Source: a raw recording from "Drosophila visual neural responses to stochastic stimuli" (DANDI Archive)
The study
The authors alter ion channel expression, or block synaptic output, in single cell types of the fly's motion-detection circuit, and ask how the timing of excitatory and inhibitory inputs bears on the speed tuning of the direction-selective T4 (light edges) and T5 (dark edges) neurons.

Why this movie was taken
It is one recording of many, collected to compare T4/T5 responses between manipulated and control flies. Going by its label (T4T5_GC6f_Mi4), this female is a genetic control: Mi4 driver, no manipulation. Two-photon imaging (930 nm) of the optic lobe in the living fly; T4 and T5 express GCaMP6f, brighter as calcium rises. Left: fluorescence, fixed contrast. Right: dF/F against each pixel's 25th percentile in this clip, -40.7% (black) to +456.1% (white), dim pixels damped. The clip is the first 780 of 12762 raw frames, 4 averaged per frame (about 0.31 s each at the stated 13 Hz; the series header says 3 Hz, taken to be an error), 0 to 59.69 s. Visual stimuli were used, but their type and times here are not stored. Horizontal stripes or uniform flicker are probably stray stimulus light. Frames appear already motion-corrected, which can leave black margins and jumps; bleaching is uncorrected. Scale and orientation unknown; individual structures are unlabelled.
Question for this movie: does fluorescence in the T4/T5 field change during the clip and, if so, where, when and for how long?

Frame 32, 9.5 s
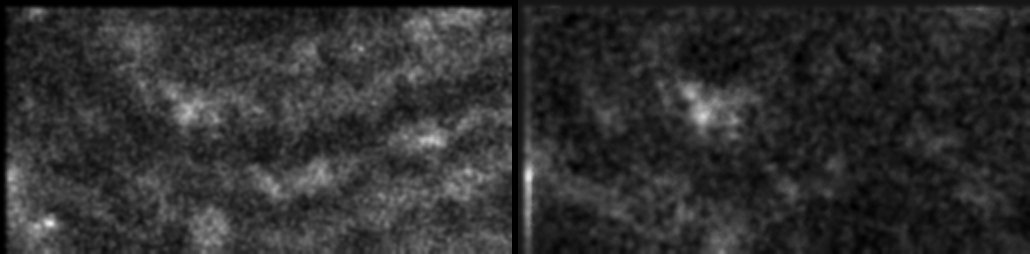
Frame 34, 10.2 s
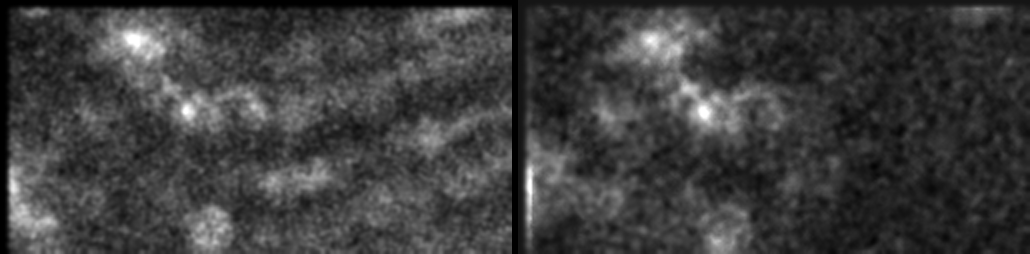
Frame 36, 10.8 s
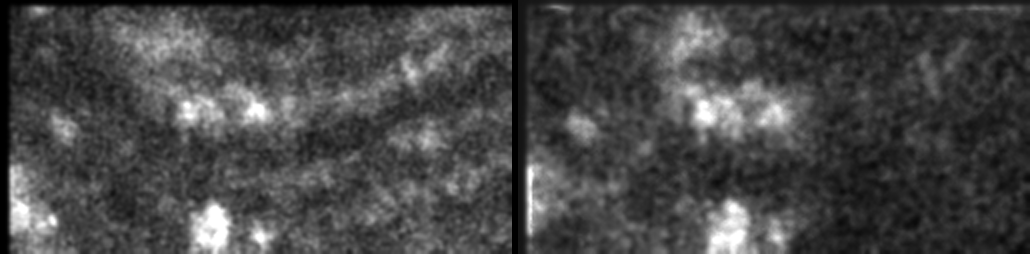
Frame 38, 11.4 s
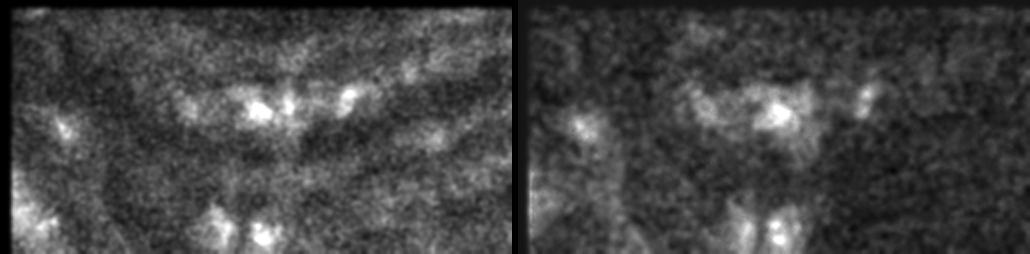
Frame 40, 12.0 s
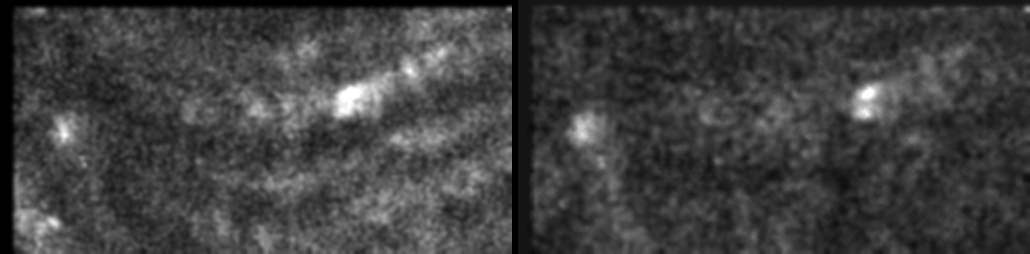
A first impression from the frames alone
Putative light-edge and dark-edge responses fall mostly in different, roughly interleaved bands, although T4 and T5 of one direction should share a layer. Frames: bouts during rising stray light are strongest in the main band and the paired clusters across the gap (10.8, 35.7, 59.7 s). Bouts during falling light are strongest in the outermost band and in the band between the main band and the clusters, with weaker deep-band activity (23.7, 48.6, 49.2 s). By eye these sites alternate in depth. The notes give map correlations of 0.69 to 0.80 within a polarity but only 0.10 to 0.28 across. Established: T4 and T5 tuned to the same direction terminate in the same lobula plate layer, so light and dark edges moving the same way should light largely the same layer. Inference: the T4-versus-T5 split alone does not explain the separation. Light and dark edges may have moved in different directions or crossed different columns, or some bands may not be lobula plate layers. Overlap is not zero: the outer end is active in both, and a small focus near the main band appears at 48.6 s.

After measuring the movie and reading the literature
Light and dark responses occupy different bands
In one fly, activity as the screen brightened and activity as it darkened lit mostly different bands of motion-detecting nerve tissue, whichever way the activity travelled along them; four other flies with bouts at similar times showed no such clean split, so it may simply reflect which parts of the cells this recording cut through.

Limits first: the stimulus log, a neuropil marker, other planes and the remaining frames are missing, so the cause cannot be tested here. The repeat test went against generality: the clean split appears in 0 of 4 other movies with bouts.

T4 and T5 are the fly's first direction-selective neurons. T4 answers light edges, T5 dark ones, and those preferring the same direction end in the same lobula plate layer. The first reader saw light and dark responses in different bands and asked why.

In this one fly the split is seen in 5 of 5 bouts. With the stray-light floor removed, brightening bouts give 342-482 units in the main band (x160-300) and 355-428 in the clusters; darkening bouts give 33-178 and 36-93. The outer band reverses this, 277-285 dark against 72-90 light. Light exceeds dark in 10 of 10 columns in the main and deep bands; dark exceeds light in 9 of 10 in the outer band but only 7 of 10 in the band across the gap. So the four-depth alternation is strong at three depths and weak at the fourth. The second dark bout also lights the main band, and the outer left end answers both.

Activity travels one way in the first light and first dark bouts and the other way in the second ones. Yet both light bouts fill the same bands, while same-order light and dark bouts fill different ones. Over responsive pixels the median polarity index is 0.64 against 0.16 for order of travel. Two sites do differ between the light bouts: the far main band (456, 215) and the left spot (288, 113). The simplest rescue, that light and dark edges merely moved differently, is weakened but not excluded, because order along one image axis is not direction on the screen.

The fraction of pixels sorted more by polarity than order is 0.88 here and 0.40-0.61 in the other four. In other2, of the same genotype, order reverses as here, but the second light and dark bouts share a band (r 0.61). Motion, dimness and genotype limit the other comparisons.

Processing: four-frame averaging blurs only ~0.3 s, and residual motion is under 1 px SD; neither, nor the choice of maximum or mean, creates the split. A single plane and a 60 s excerpt with only one full four-bout cycle could well create it by selection.

I favour, at about 40%, a plane cutting separate parts of T4 and T5, whose dendrites lie in M10 and Lo1. It does not readily explain two light and two dark depths. Oblique edges in lobula plate layers (about 22%) and uneven columns or labelling (about 22%) remain open. A true polarity split of terminals is unlikely (about 4%). The source paper could not be opened; nearest opened work is PMC8769539.

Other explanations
1. Lobula plate layers with light and dark edges moving in different (oblique) directions, each lighting one horizontal and one vertical layer: about 22%. For: four even depths; diagonal motion overlaps the regions of two cardinal directions (PMC5047565); D2 lights all four. Against: L1 and L2 run in opposite order yet light the same bands; L1 and D1 run in the same order yet light different ones; in other2 L2 and D2 share a band (r 0.61). Not excluded.
2. Different columns, or uneven labelling or health of T4 and T5 in this plane, within lobula plate layers: about 22%. For: one fly, patchy activity, other flies differ. Against: the split is by depth at the same x columns and repeats over bouts.
3. Weak direction selectivity, so both orders drive one layer: about 9%. Explains L1=L2 (median order index 0.15 in the main band), not the light/dark split.
4. Artefact of stray light, dF/F baseline, motion or focus: about 3%. Against: travelling waves, floor subtracted, motion too small.
5. T4 and T5 terminals truly separated by polarity in the lobula plate: about 4%. Against: established shared layers, no repeat (0 of 4).

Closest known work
Nearest: PMC8769539 (opened at passages): light and dark edges in several directions; terminals sorted by contrast preference and by lobula plate layer A-D; pixels under a contrast-selectivity threshold discarded. Same: polarity-selective pixels are routine. Differs, and left as new: in this one fly they form alternating depths across the same columns, with little dependence on order of travel.
PMC5582866 (opened at passages): T4 light, T5 dark, four directions, terminals in four shared layers, dendrites in medulla and lobula. No paired-depth polarity bands in the passages read.
PMC6361130 (opened at passages): T4 dendrites only in M10, T5 only in Lo1, axons in four layers; anatomy that could give polarity-only layers, no activity.
PMC5047565 (opened at passages): diagonal gratings overlap regions of two cardinal directions; bears on rival 1.
PMC8371135 (abstract only): inputs carrying light (ON) information to T5; a lead for minor cross-polarity activity.

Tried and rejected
Motion or focus as cause: residual shifts too small. Stray light as cause: floor subtracted, waves local. Saturation: <=0.7% of pixels in frames checked. Dependence on the map statistic: split holds with event mean or top-4 frames (polarity 0.67/0.64, order 0.17/0.16), so it does not come from taking maxima. Direction from the shape of the light rise and fall: inconclusive. Sub-layer shift between L1 and L2: none convincing. Repeat in other flies: failed, 0 of 4; in other3 L1-D1 (0.45) exceeds L1-L2 (0.38), in other6 L1-D1 (0.45) exceeds L1-L2 (0.22). In others, polarity and order indices are near a control pairing in other5 and other3, so those are uninformative as well as negative. Timing order in other3, other5 and other6 too mixed to use. Source paper not readable.

